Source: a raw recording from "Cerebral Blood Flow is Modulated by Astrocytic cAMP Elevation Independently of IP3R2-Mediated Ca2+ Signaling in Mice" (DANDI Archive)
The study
Astrocytes wrap the brain's blood vessels. The authors ask whether a rise in astrocyte cAMP changes vessel diameter, and whether that needs calcium release through IP3 receptor type 2 (IP3R2). bPAC, a bacterial enzyme that makes cAMP under blue light, is expressed in mouse cortical astrocytes by AAV.

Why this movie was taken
It is one of many recordings of wild-type and IP3R2-knockout mice given light pulses; it was not chosen for what it shows and may be uneventful. An awake IP3R2 wild-type female, 18 weeks, with bPAC is filmed from above over somatosensory cortex with a one-photon macroscope (560 nm excitation, 5 raw frames/s). Astrocytes carry Pink Flamindo, which brightens as cAMP rises; vessels are dark and single cells are not resolved. Left: fluorescence at fixed contrast. Right: smoothed brightness change from the first 18 s (grey none, white brighter, black dimmer; ±12.1%). Blue light is on at 18.9-19.9 s; an even flash then is light leaking into the camera. The clip runs 0-119.2 s, 150 frames, 4 raw frames averaged in each (0.8 s apart), an excerpt of 1600 raw frames. Scale unknown. Blood volume, movement and bleaching also change brightness; motion and bleaching are uncorrected.

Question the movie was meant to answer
Does the astrocyte cAMP signal change after the blue-light pulse in a wild-type mouse, and if so when, where and for how long?

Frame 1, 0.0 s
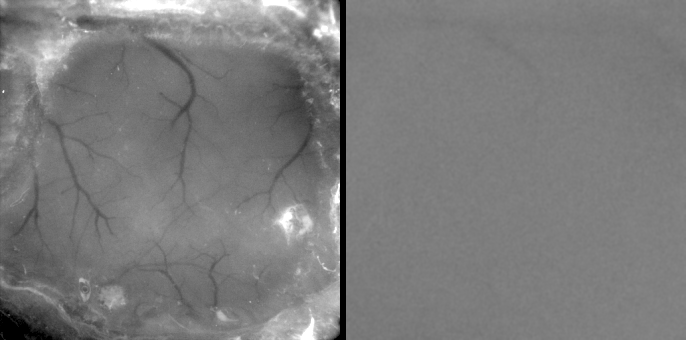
Astrocytes tile the cortex beneath this window, and their endfeet ensheathe vessels that dive from the surface, so they are placed to link neuromodulator signals to blood flow. In an awake animal, noradrenaline and other Gs-coupled inputs normally make them produce cAMP through their own adenylyl cyclases, and phosphodiesterases break it down. Here bPAC bypasses the receptors: blue light should make the astrocytes convert ATP to cAMP directly, and Pink Flamindo should brighten as cAMP rises. This mouse keeps IP3R2, the main route for calcium release from astrocyte endoplasmic reticulum, so any calcium response downstream of cAMP remains possible.

At this moment, before light, the astrocytes sit at resting cAMP. The sensor gives a diffuse glow across the cortex, pooled from many cells and their fine processes, and the change map is almost flat across the parenchyma, including the central close-up. Branching pial vessels stand out dark because blood carries no sensor and haemoglobin absorbs the light. A faint dark trace along the large upper vessel probably reflects slight movement or a change in blood volume, rather than cAMP. The brightest patches at the margins are probably tissue or material around the window, so they are poor guides to astrocyte signalling.

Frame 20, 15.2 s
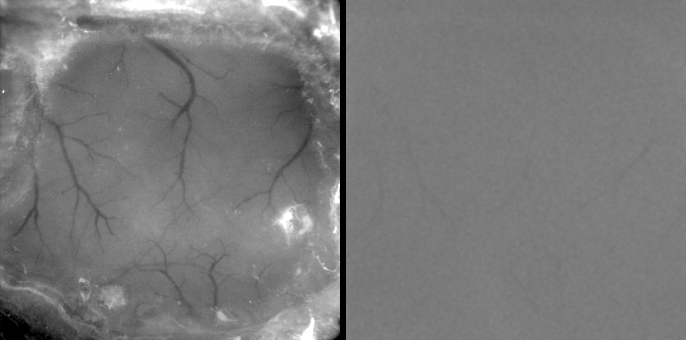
The astrocytes hold near resting cAMP through this interval, before any blue light: Pink Flamindo across the parenchyma ends close to where it began, with no lasting rise.

What fluctuates is mainly the vasculature, and its parts do not move together. The large pial trunks brighten briefly near 4.8 s and more strongly from about 12.0 to 14.4 s, then return to baseline or slightly below it, leaving faint dark lateral traces at 15.2 s. At 12.8-14.4 s, while the trunks are bright, a thin diagonal branch and an arching branch below it turn dark instead. These two are fainter in the raw fluorescence and cross the trunks, so they are probably small pial arteries lying over veins. Arousal could dilate the arteries while the veins briefly hold less blood; in awake mice, locomotion begins with a fall of haemoglobin in large draining veins (PMC11931294). The upper margins brighten as the central cortex dims by about 1%, so movement probably contributes, but a focus shift alone does not easily drive neighbouring vessels in opposite directions. An astrocyte cAMP rise should spread through parenchyma rather than trace lumens, and must exceed and outlast these reversals.

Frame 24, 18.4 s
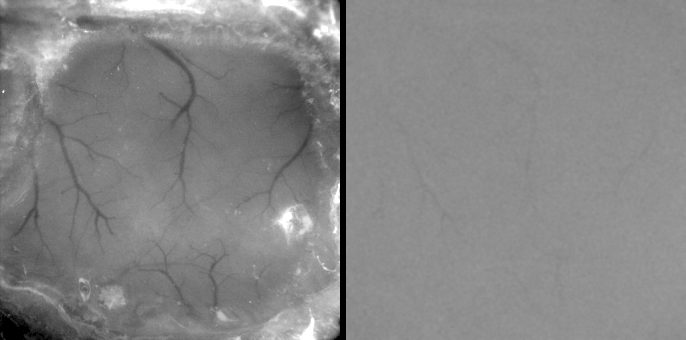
The astrocytes stay near resting cAMP up to 17.6 s: Pink Flamindo remains flat across the parenchyma, and the faint vascular traces seen at 15.2 s fade, so those were passing blood-volume or movement effects.

At 18.4 s the whole field brightens slightly and almost evenly in a single step. This is probably not yet cAMP. The averaging window starting at 18.4 s likely overlaps the onset of the blue pulse at 18.9 s, so leaked light explains a step this uniform and abrupt. bPAC begins cyclising ATP soon after it absorbs light, but cAMP must accumulate and bind the sensor, which should take seconds.

The pial vessels lag behind the surrounding cortex and so look faintly dark. Haemoglobin absorbs blue light strongly, so blood probably returns less of the leak; slight dilation could look similar. Neither a vascular response nor an astrocyte response is established yet. The test is what remains once the light goes off.

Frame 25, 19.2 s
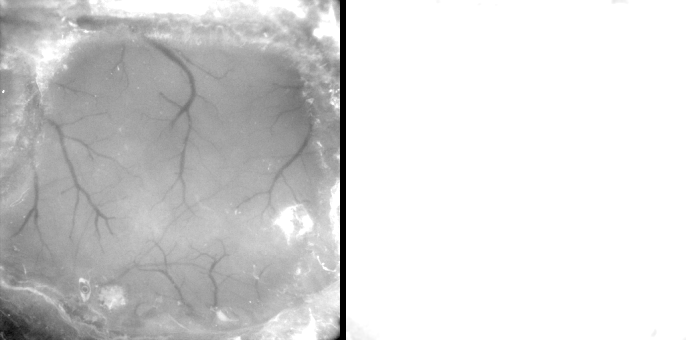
The astrocytes are now under blue light, so their bPAC should be switching on: its flavin absorbs the light, and the enzyme shifts into a state that turns ATP into cAMP without any receptor. This frame cannot show that product. Leaked light drives the change map past its upper limit almost everywhere, including margins that are poor guides to astrocyte signalling. A jump this large and uniform within 0.8 s is not a cAMP rise, and any small early Pink Flamindo signal is buried beneath it.

The pial vessels keep the same branching and show no obvious change in calibre, although small changes would be missed here. In other work, bPAC's active state decays over several seconds to tens of seconds in the dark, so cAMP production probably outlasts the pulse until enzyme shut-off and phosphodiesterases catch up. Parenchymal brightness remaining after 19.9 s would be the first usable evidence.

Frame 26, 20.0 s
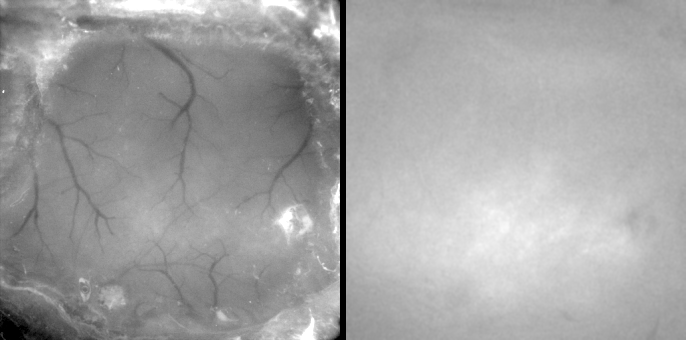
The astrocytes in the lower-central cortex now give the first candidate cAMP signal. With the blue light off, the saturating flash has collapsed, yet Pink Flamindo stays well above baseline in a broad, soft-edged patch between the upper and lower vessel trees. It spans parenchyma rather than tracing vessels, as expected if many bPAC-expressing astrocytes are producing cAMP together. The patch probably marks where bPAC, sensor or light dose is greatest; that region also has brighter resting fluorescence.

The weaker rise extends even over the margins, so some of it is probably leaked light caught at the end of the pulse. Blue light can also briefly brighten other mApple-based red sensors without any ligand, and Pink Flamindo shares that fluorophore, so a rise this early is not proof of cAMP. A cAMP signal should persist or grow over the next seconds, whereas photoactivation should fade. The pial vessels show no clear calibre change or vessel-shaped signal yet.

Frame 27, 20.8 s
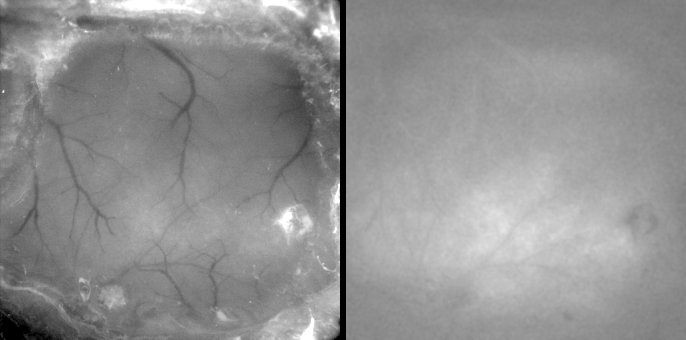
The lower-central astrocytes keep their Pink Flamindo signal about a second after the light ends, while the weak rise over the upper cortex and margins falls back toward baseline. This supports the earlier reading that much of the even component was leaked light. What remains is a patch of parenchyma, slightly dimmer than at 20.0 s but standing out more clearly from its surroundings. That fits cAMP made locally by bPAC, although sensor photoactivation that has not yet faded would look similar.

Thin vessels now cross the patch and its lateral flank as dark lines, including the fine diagonal branch, which is also easier to see in the raw image. Sensor-free blood would brighten less than the astrocytes around it, but early dilation, with more blood absorbing light, is possible. The large upper vessel instead leaves a faint bright trace. The same pairing, thin branches dark and upper vessel bright, occurred at 12.8-14.4 s before any light, so it needs no cAMP: spontaneous dilation, or arousal by the flash, could produce it. No uniform vascular response is established.

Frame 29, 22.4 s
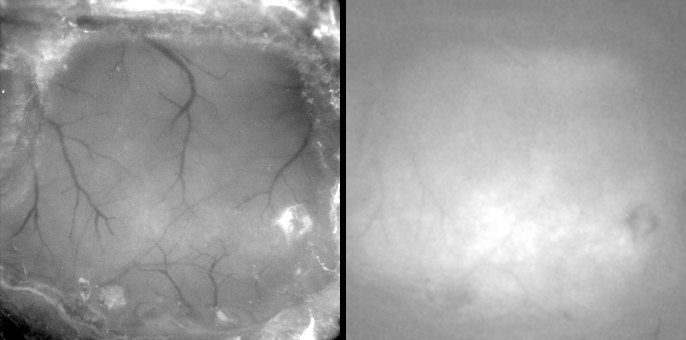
The astrocytes are now probably accumulating cAMP in the dark. Pink Flamindo climbs in the lower-central core from about 8% above its start at 20.8 s to about 12% by 22.4 s, when the core approaches the top of the scale. Leaked light ended with the pulse and photoactivation alone should fade, so this growth strengthens the cAMP reading, with bPAC still outpacing phosphodiesterases about 2.5 s after light-off.

Upper and lateral cortex brighten too, while the upper margin stays near baseline. cAMP could not diffuse that far between astrocytes in under two seconds; more likely astrocytes across the window make it in parallel, with the most signal where bPAC, sensor or light dose is greatest.

The bright trace along the large upper vessel fades. The dark diagonal branch looks fainter mainly because the patch nears the top of the scale; it remains darker than the tissue beside it, only slightly less so than at 20.8 s. A sensor-free lumen within brightening tissue would do this, so lasting dilation is neither shown nor excluded. Falling blood volume or a focus shift could add to the widespread brightening, so not all of it need be cAMP.

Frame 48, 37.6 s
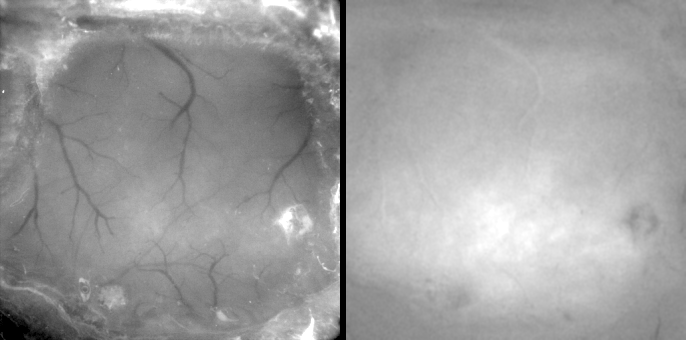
The lower-central astrocytes hold cAMP high long after the light ends. Their Pink Flamindo signal reaches a broad plateau by about 23.2 s, roughly 12% above its start in the raw fluorescence, and begins to ease only in the mid-30s; at 37.6 s it is still about 11% up, almost 18 s after light-off. The core often exceeds the change map's upper limit, so the map shows no sharp peak. Leaked light cannot explain a plateau this long, and the rise in darkness makes photoactivation an unlikely main cause. Lingering bPAC activity probably nearly balances phosphodiesterases; slow cAMP unbinding from the sensor may add to it. The patch does not travel outward, which favours local production over a spreading wave.

The large pial trees darken together at 23.2-24.0 s, by about 1% relative to their flanks, and stay darker to 35.2 s. Sensor-free lumens within brightened tissue would do much of this; the preceding bright trace may have hidden it until 22.4 s, and slight dilation could add to it. From 36.0 s the margins brighten abruptly, the tissue shifts by a small fraction of a vessel's width, and by 37.6 s the upper vessel is bright. Movement probably contributes, and a similar reversal occurred before light, so a cAMP-driven vascular response is not established.

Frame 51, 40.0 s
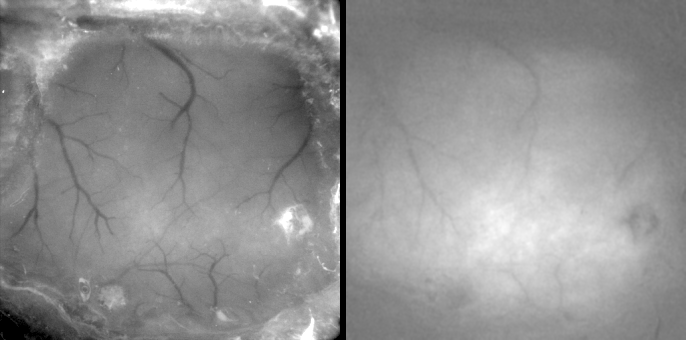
The lower-central astrocytes still hold high cAMP about 20 s after light-off: their Pink Flamindo patch stays bright in the same place while the vessel signal around it reverses. The slow, stationary parenchymal signal therefore separates from the fast vascular one, as expected if cAMP made locally by lingering bPAC is being cleared only gradually.

The vessels behave as two groups. At 38.4-39.2 s, as the large upper vessel's bright trace weakens, the thin diagonal branch darkens across the patch and is easier to see in the raw fluorescence. By 40.0 s the upper vessel, lateral branches and lower tree have turned dark together, while the diagonal branch recovers part of its brightness. Thin probable arteries dilating as the trunks hold less blood, then the trunks refilling, would give this order, as in the pre-light episode. A shared cause such as arousal or a change in blood pressure is likelier than a new local astrocyte signal. However, the margins and upper lateral cortex dim at the same time, and no calibre change is obvious in the large vessels, so movement or a focus shift probably contributes.

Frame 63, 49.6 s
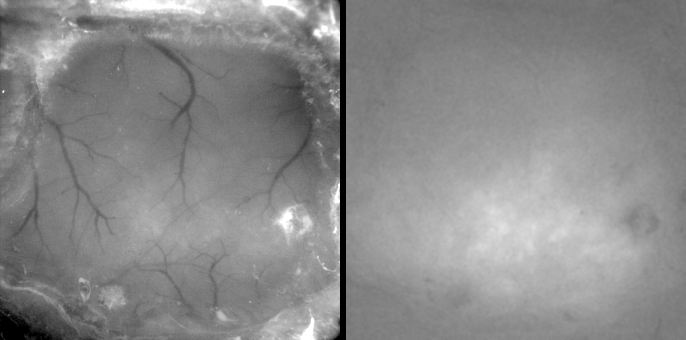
The astrocytes are clearing cAMP faster than bPAC makes it. Their Pink Flamindo signal keeps falling gradually across the window, in the lower-central core from about 10% above its start at 41.6 s to 7.6% at 49.6 s, about 30 s after light-off. bPAC is probably relaxing to its dark state while phosphodiesterases degrade the remaining cAMP. The upper cortex now looks close to baseline, only 1-2.5% up, but the upper margin, which gained little after the light, has sunk by about 1%. Measured against that margin, the upper cortex still keeps roughly half of its early rise, so it is not yet back to rest. The patch seems to shrink partly because its weaker flanks approach the falling baseline first; its core stays put, so nothing suggests a retreating wave.

The pial vessels do not follow this slow course. Their dark traces persist to 41.6 s, nearly vanish at 43.2 s, return across several trees at 44.8 s, reappear only faintly at 48.0 s and are almost gone by 49.6 s. Such quick, shared reversals fit arousal-linked blood-volume changes or movement better than sustained dilation driven by astrocyte cAMP.

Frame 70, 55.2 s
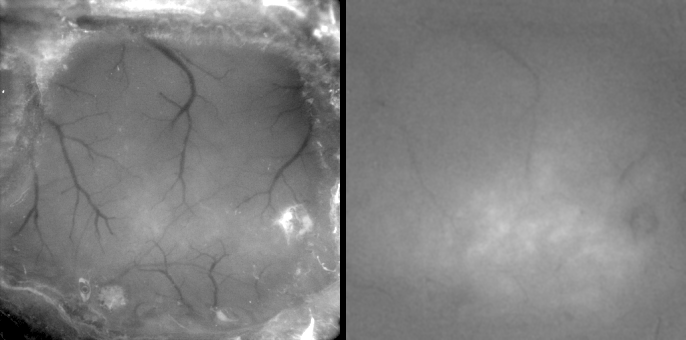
The lower-central astrocytes keep clearing cAMP, but slowly: their Pink Flamindo signal holds through about 51.2 s, then steps down by 52.8-53.6 s and is lower again at 55.2 s, though still about 5% above its start some 35 s after light-off. Phosphodiesterases probably now outpace what remains of bPAC activity. The upper cortex and margins dim in the same steps, the upper cortex to slightly below baseline, so bleaching, blood volume or movement probably deepens the apparent fall.

Within the patch, small brighter islands keep their positions as the whole dims. They probably reflect uneven bPAC or sensor expression among groups of astrocytes, not cAMP moving between cells.

The pial vessels again change faster than the astrocytes. The large upper vessel carries a faint bright trace at 50.4 s, then it and the lateral trunks on both flanks darken together at 52.0 s, lighten in part by 53.6 s and darken again by 55.2 s. Small shared fluctuations like these occurred before light too, so they remain weak evidence for cAMP-driven dilation.

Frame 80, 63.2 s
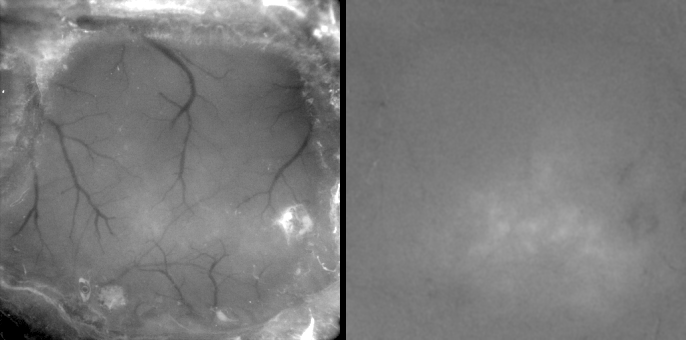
The lower-central astrocytes continue to clear cAMP, and by 63.2 s, about 43 s after light-off, Pink Flamindo is only modestly above baseline there. The decline is uneven: the signal roughly holds through 57.6 s, falls by 60.8 s, recovers slightly at 61.6 s and dips again at 63.2 s. Upper cortex and margins share these small swings, so the steps are probably blood volume or movement riding on a slow decay, rather than bursts of phosphodiesterase activity. Upper cortex ending slightly below baseline also fits bleaching, which would make clearance look faster than it is.

The brighter islands stay fixed while the diffuse signal around them fades, supporting lasting local differences in bPAC, sensor or cAMP turnover rather than spread between cells.

The large upper vessel flips from dark to bright at 56.8-57.6 s, then blends into its surroundings from 59.2 s. Brief narrowing or movement could explain this; with cAMP still raised, no sustained vascular change accompanies it.

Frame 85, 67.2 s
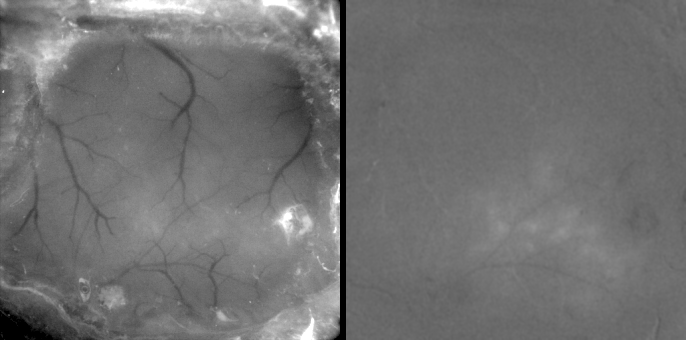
The lower-central astrocytes still hold some excess cAMP about 47 s after light-off. Their Pink Flamindo signal keeps its fixed islands, flickers slightly through 65.6 s, then dims by 67.2 s. Upper cortex dims alongside, below baseline, so blood volume, movement or bleaching probably accounts for part of this step.

The clearer change is vascular. By 67.2 s the thin diagonal branch and an arching branch below it darken across the patch, after only a faint hint at the lower margin at 66.4 s. The diagonal branch is also easier to see in the raw fluorescence, while the large upper vessel shows no matching darkening. Selective filling of thin vessels suggests dilation, perhaps of small pial arteries; in other awake-mouse work, arteries dilate within seconds of arousal or movement while veins change little. The diagonal branch did much the same at 20.8 s. Because cAMP is falling smoothly, an abrupt darkening this late points away from cAMP as its direct trigger, though a focus shift remains possible.

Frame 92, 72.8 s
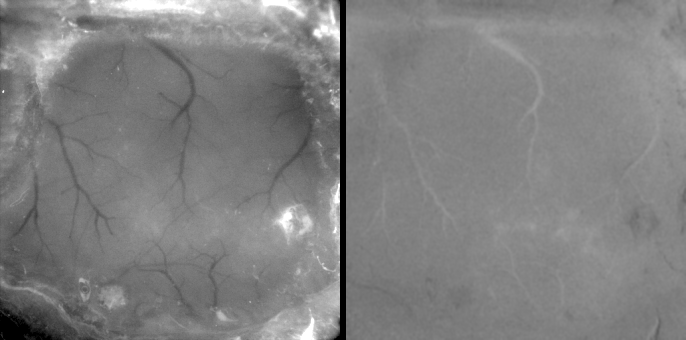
The lower-central astrocytes have cleared most of their excess cAMP by about 53 s after light-off. Their broad Pink Flamindo patch loses contrast between 68.8 and 72.0 s, leaving a few faint islands in their original positions. The brightening of the wider cortex and upper margin at 72.8 s is not renewed cAMP, because the patch does not lead it; blood volume or movement is more likely.

The vessels again split into two groups. The thin diagonal and arching branches keep some darkening at 68.0 s and lose it by 68.8 s, so any dilation there was brief. The large upper vessel and one lateral tree turn bright from 69.6 s, the other trees by 71.2 s, and all remain bright at 72.8 s. At 71.2 s, with the trunks bright, the two thin branches darken again, then recover by 72.8 s. This repeats the opposition seen before the light: probable small arteries dilating while the trunks, if veins, hold less or better-oxygenated blood, which absorbs less at 560 nm. The margins also brighten at 69.6-70.4 s and the tissue shifts slightly, so movement or arousal is a likely trigger. With cAMP nearly cleared and the pattern already present before light, no cAMP-driven vascular response is established.

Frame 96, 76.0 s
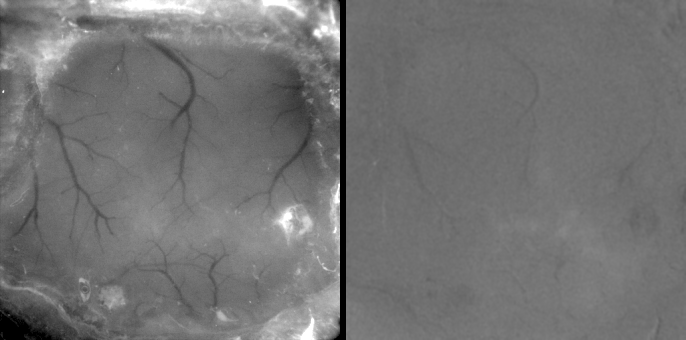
The lower-central astrocytes keep only a small excess of cAMP about 56 s after light-off. Their Pink Flamindo islands remain faintly brighter than the surrounding cortex in the same places, while the whole field dims by 73.6 s, partly recovers by 74.4 s and falls again by 76.0 s, leaving upper cortex below baseline. The margins share these swings, so they are not steps in cAMP clearance; blood volume, movement or a focus shift is more likely.

The pial vessels reverse again. The large upper vessel's bright trace weakens but lasts through 75.2 s, then turns dark by 76.0 s, as do the lateral branches. Refilling after brief narrowing would do this, as would the end of a spell of better-oxygenated venous blood. However, one lateral vessel darkens first along its lower stretch while its upper stretch is still bright, which fits slight tissue displacement as well as uneven filling. With cAMP nearly cleared, this looks like ongoing spontaneous vascular fluctuation or movement.

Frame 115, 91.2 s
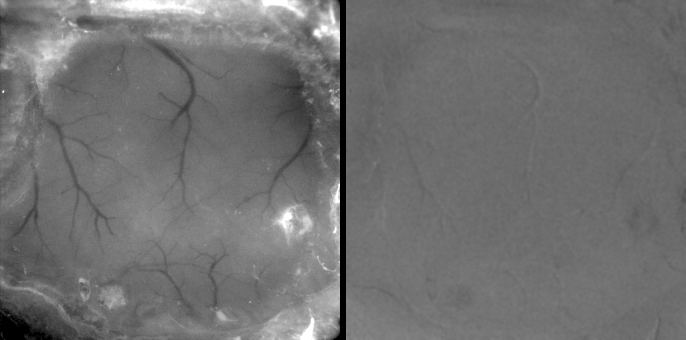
The lower-central astrocytes have probably returned close to resting cAMP. Their last Pink Flamindo islands are faint at 78.4-80.8 s, barely visible at 83.2 s and indistinguishable from surrounding cortex by 86.4-91.2 s, so the local excess lasted roughly 60-65 s after light-off. By then bPAC has probably reverted to its dark state and phosphodiesterases have cleared what it made. The whole cortex and the margins now sit about 1-2% below their starting level, which fits bleaching, blood volume or movement better than cAMP below rest. A small residual excess could be hidden beneath that drift.

The large upper vessel, lateral trees and lower tree turn bright together at 77.6 s, and traces persist on and off through 89.6 s, outlasting the cAMP islands. The thin branches join in differently: the arching one is bright at 81.6 s, and it and the diagonal branch stand out as bright lines at 88.0 s, the reverse of their darkening at 67.2 s. Slight narrowing of these probable arteries would do this, with cAMP near rest. By 91.2 s the traces weaken, and bright and dark edges lie side by side along some vessels, so tissue displacement contributes. No cAMP-linked calibre change is established.

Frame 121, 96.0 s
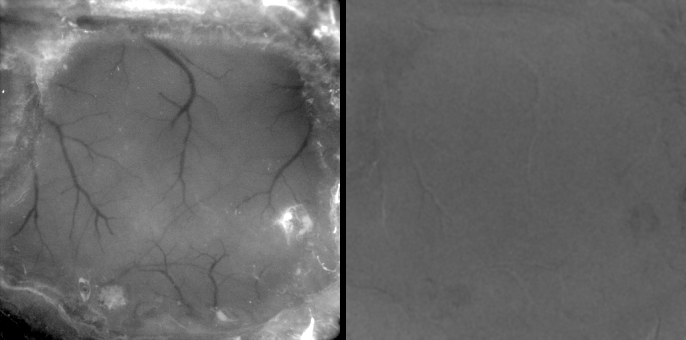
The lower-central astrocytes stay close to resting cAMP more than 70 s after the blue light ended: their Pink Flamindo islands do not return, even when the whole cortex brightens slightly at 92.8-93.6 s. The upper cortex and margin brighten again at 95.2 s, then the entire field drops below baseline at 96.0 s. Swings this fast, shared with the margins, fit movement or blood volume rather than cAMP being made and destroyed within a second.

The thin diagonal branch brightens at 92.0-93.6 s, joined by the arching branch below it, and both have faded by 95.2 s. These are the branches that darkened at 67.2 s, so brief narrowing is plausible, as in the spontaneous vasomotion of small pial arteries. Their changing in both directions with cAMP near rest weakens any link between the diagonal branch's darkening at 20.8 s and cAMP. The larger trunks also brighten, then nearly vanish by 96.0 s, so a shared focus shift remains possible.

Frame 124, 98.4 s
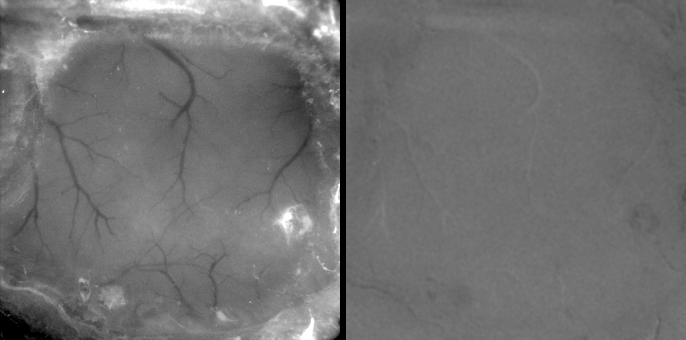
The lower-central astrocytes show no renewed cAMP rise almost 80 s after the light. The whole cortex, margins included, recovers from its 96.0 s dip in small steps and by 98.4 s lies only slightly below baseline, with no bright islands reappearing in the former patch. A dip that reverses within about 2.5 s everywhere at once cannot be bleaching, which does not recover this way, and fits blood volume or movement far better than cAMP turnover. So bleaching explains less of the late low baseline than the 96.0 s frame alone would suggest.

The large upper vessel regains a bright trace from 96.8 s and keeps it through 98.4 s, while lateral branches brighten more faintly. Along one lateral vessel, the paired bright and dark edges of 96.0 s give way to a mostly bright line, as expected if displaced tissue settles back. Slightly less blood or better-oxygenated blood could sustain these traces, but with cAMP near rest they look spontaneous.

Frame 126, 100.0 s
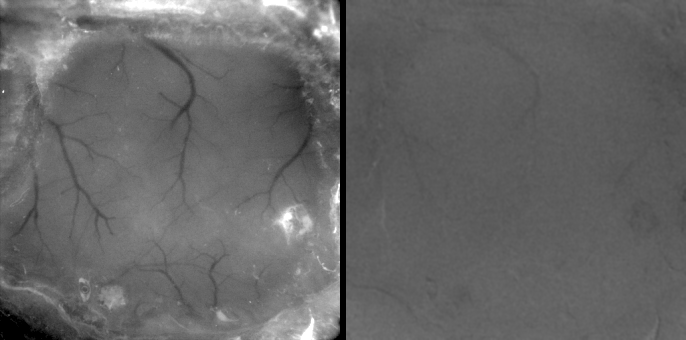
The astrocytes stay near resting cAMP about 80 s after the light. Their former patch gains no islands, and Pink Flamindo falls in two quick steps across cortex and margins, ending below baseline by 100.0 s. This second field-wide dip within 4 s again fits movement or blood volume, not cAMP clearance or bleaching.

The pial vessels reverse within one 0.8 s step. By 99.2 s the large upper vessel and the lateral trees have gone from bright to dark, most sharply along one lateral trunk and its branches. That trunk has largely faded by 100.0 s, although the surrounding cortex keeps dimming, so the vessel signal and the field-wide signal are partly separate. Brief refilling with blood, perhaps during arousal, could darken these lumens. However, the outermost lateral vessel keeps a bright edge throughout, so displacement probably contributes. With cAMP near rest, the swing is probably spontaneous.

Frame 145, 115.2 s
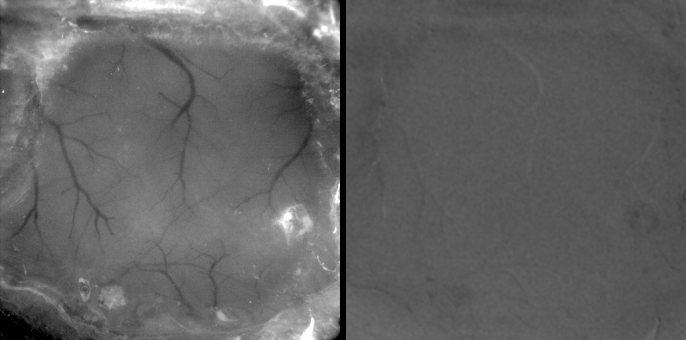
The astrocytes stay near resting cAMP to about 95 s after the light ended. Pink Flamindo drifts to about 3-4% below its starting level, but the margins sink by as much and no islands return in the former patch, so this is shared optical or blood-volume drift rather than cAMP falling below rest, and there is no sign of a delayed second rise.

The pial vessels continue to fluctuate. The large upper vessel and one lateral trunk are darkish over 102.4-108.8 s, and the upper vessel turns bright by 110.4 s. At 112.8 s the upper cortex and margin brighten briefly as the outermost lateral vessel and upper vessel brighten; the opposite trunk is still faintly dark and follows by 113.6 s. At 113.6-114.4 s all the large trees are bright, while the thin diagonal and arching branches, faintly bright at 112.0-112.8 s, turn dark. By 115.2 s most of this has faded, with the upper vessel's trace lasting longest. The same opposition of thin branches and trunks appeared at 12.8 s, before any light, so it needs no cAMP rise; arousal, with small arteries dilating as trunks hold less blood, is plausible, and movement probably explains the brief field change.

